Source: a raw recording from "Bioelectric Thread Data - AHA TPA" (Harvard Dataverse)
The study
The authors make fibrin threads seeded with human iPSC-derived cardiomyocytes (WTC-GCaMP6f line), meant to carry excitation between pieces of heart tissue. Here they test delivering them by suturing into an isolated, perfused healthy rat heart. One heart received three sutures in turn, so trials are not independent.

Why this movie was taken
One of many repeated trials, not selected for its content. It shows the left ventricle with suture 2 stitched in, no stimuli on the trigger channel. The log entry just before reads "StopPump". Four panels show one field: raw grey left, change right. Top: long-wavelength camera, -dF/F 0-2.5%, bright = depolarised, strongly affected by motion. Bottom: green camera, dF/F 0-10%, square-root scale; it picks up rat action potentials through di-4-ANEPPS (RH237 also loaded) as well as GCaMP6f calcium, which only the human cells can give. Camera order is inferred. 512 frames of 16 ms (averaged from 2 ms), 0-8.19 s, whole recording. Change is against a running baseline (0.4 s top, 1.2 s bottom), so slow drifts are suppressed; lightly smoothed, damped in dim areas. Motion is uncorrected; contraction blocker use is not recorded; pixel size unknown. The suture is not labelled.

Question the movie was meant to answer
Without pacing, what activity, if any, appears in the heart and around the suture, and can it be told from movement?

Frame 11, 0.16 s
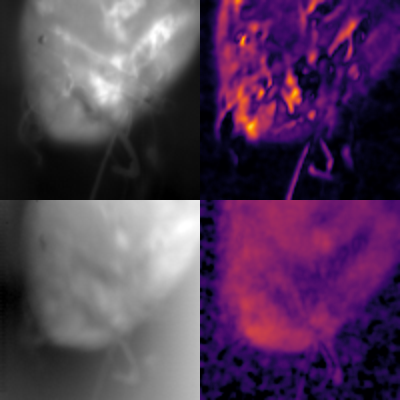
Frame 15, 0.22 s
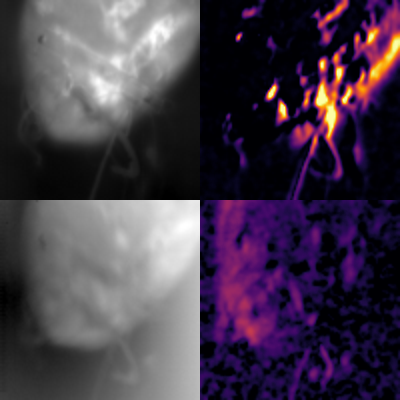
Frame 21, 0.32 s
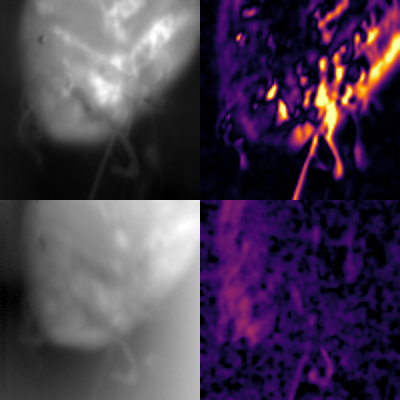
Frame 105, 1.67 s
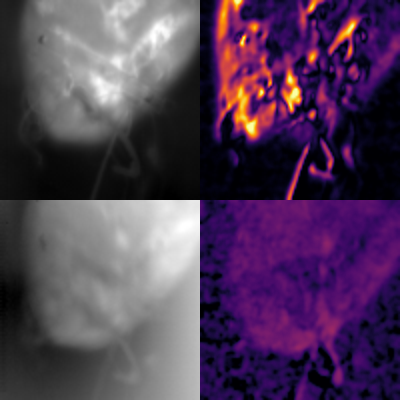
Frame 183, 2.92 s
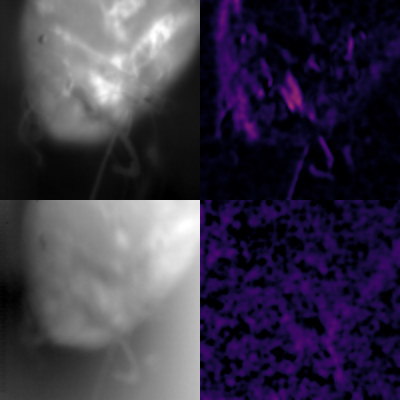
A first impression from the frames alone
Human spot and rat ventricle ignore each other: no capture in either direction. Seen and noted: 22 rat upstrokes at about 0.37 s intervals continue unchanged through the human event. Seventeen beats pass before it begins and beats at 7.18, 7.55 and 7.92 s follow it, without evoking a comparable signal; each adds only the 1.4-1.7% voltage-like rise. Inference: freshly sutured cells are electrically uncoupled, or too few to drive the rat tissue and themselves not excitable at rat rates. Because the thread is meant to carry excitation, this is direct though single-event evidence about its function immediately after delivery.

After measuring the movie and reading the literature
No beat-for-beat link at a fresh human graft spot
A small spot near stitched-in human heart-cell thread lit up once in two 8-second recordings, and 39 of the 40 rat heartbeats that could be tested were not followed by such a flash, so there was no steady beat-for-beat link, but one flash cannot show whether rat and human cells never influence each other.

What cannot be tested comes first. There is one human event, so neither its phase to the rat beat nor its effect on the rat can be given a rate. No slow pacing, 2 ms data or cell-free thread was available.

What is seen: the rat wall shows 22 voltage upstrokes at 369 +/- 5.5 ms. Once, a compact spot near the strand entry brightens slowly from about 6.56 s, peaks at 6.82 s and fades by about 7.6 s. It is in the raw grey image, so the colour scale and running baseline did not create it. Only the human cells carry a calcium reporter, so a human calcium transient is the best reading (inference).

Does the rat drive the spot? Rat beats add brief 0.5-1.0% blips there, the host signal known to appear over uncoupled grafts (PMC7523067). With motion regressed out, 17 of 17 earlier beats here and 22 of 22 in movie 009 are followed by less than 0.8% of an event; a 2% copy added to the data is recovered. With the 18th beat, which the event followed, that is 39 of 40 without response. Steady coupling is therefore unsupported, while capture of up to about one beat in ten remains possible. Against this, fits without motion regression are positive (1.95% and 4.55% as a train), and one ring-subtracted 009 fit is 2.2 SE above zero. The plain beat average at the spot is flat by 96 ms, which favours motion and drift, but a weak hidden response is not excluded, nor is a fused steady plateau.

Does the spot drive the rat? In this one event, no: the spanning interval is 368 ms, the next are 379, 360 and 376, no extra upstroke appears and neighbouring tissue is not early. A 10-16 ms phase advance began before the event. A 0.69% rise in the other camera at the spot, of the wrong sign for depolarisation, is unexplained.

The first reader's pattern holds, with corrections: 18 beats precede the event, the 6.79 s beat was omitted, and blips are smaller. 'Ignore each other' is too wide. Onset 135-140 ms after a beat lies near the 89 +/- 50 ms of intermittent entrainment in acute rabbit implants (PMC12477673). Injury rather than uncoupling could also explain it; the record mentions shearing.

Independent grafts are well documented, including 6 of 6 rat epicardial patches (PMC4498815). Only the sutured-thread setting is left as new, for one spot in one heart.

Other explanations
1. The one event was triggered late by a rat beat (field effect or stretch), about 10%. For: onset 135-140 ms after the 6.425 s beat, against 89 +/- 50 ms in acutely implanted tissue (PMC12477673). Against: 39 of 40 beats evoke nothing; about a quarter of random onsets fall in that window. Phase test impossible with n=1.
2. Human cells injured or inexcitable at 2.7 Hz, so coupling was not really tested, about 30%, overlapping the main explanation. For: one event in about 16 s against about 1 Hz on microthreads (PMC6004416) and 0.34 Hz (PMC12477673); record mentions shearing. Untested.
3. Motion, debris or focus artefact, under 5%. Against: fixed place, smooth rise and decay, 17 earlier beats of motion give at most 0.45% of it even without motion regression. For: a 0.69% rise in the other camera is unexplained.
4. Human event captured the rat unseen, under 3% for this event: no extra upstroke, intervals within 2 SD, no early neighbouring activation; 16 ms sampling limits the last test.
5. Weak beat-locked response hidden in motion, about 5%: unregressed fits are positive; regression on beat-locked components could absorb some of it, though its standard errors include that overlap and the plain beat average at the spot is flat.

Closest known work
Nearest opened: PMC12477673 (opening and passages). Human iPSC mini-tissues placed in Langendorff rabbit hearts; within 1-2 h independent or drifting, sometimes entrained 2:1-4:1 at 89 +/- 50 ms, no evidence of gap junctions, field effect proposed. Same: acute, ex vivo, human calcium against host rhythm. Left as new here: only the format (sutured fibrin thread, rat, GCaMP6f), with one event against their many.
PMC4498815 (opened, passages): rat, 4 weeks; 0/6 epicardial patches coupled, 10/10 intramyocardial grafts coupled. Differs in time and format.
PMC7523067 (opened, passages): GCaMP3 grafts in guinea pig fire independently while RH237 over them follows the host. Same dual signal; 2 weeks.
PMC6004416 (opened, passages): stem-cell cardiomyocytes on fibrin microthreads, in vitro only.
PMC5003011 (abstract opening only): fibrin sutures with mesenchymal cells in rat heart.
PMC12787915, PMC10299342 (not opened): early graft-host coupling.

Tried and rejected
Spot-minus-ring averaging gave +0.25-0.35% at 80-180 ms in both movies, resembling the refuting signal; the spot itself shows +0.01% and -0.01%, ranks 51% and 48% among tissue pixels, so it arises from ring motion. Train fits without motion regression are positive (1.95%, 4.55%) and fall to 0.15% and 0.0% with it; the unregressed values are not used but are reported. A matched-filter peak of 10.6% at 4.72 s came from detrending into the event; truncated, 1.4%. First decoding script failed and was redone. Local-contrast search in the 2 s movies found only moving edges.

Processing as a cause: the event is present in the raw grey panel, so baseline subtraction and colour scaling did not make it; the square-root display exaggerates small rat blips and clips the peak; 8-to-1 frame averaging hides timing shifts below about 5 ms. The 1.2 s baseline could suppress a steady calcium rise from summed responses, and the fits' constant term would too, so a fully fused plateau is not excluded.

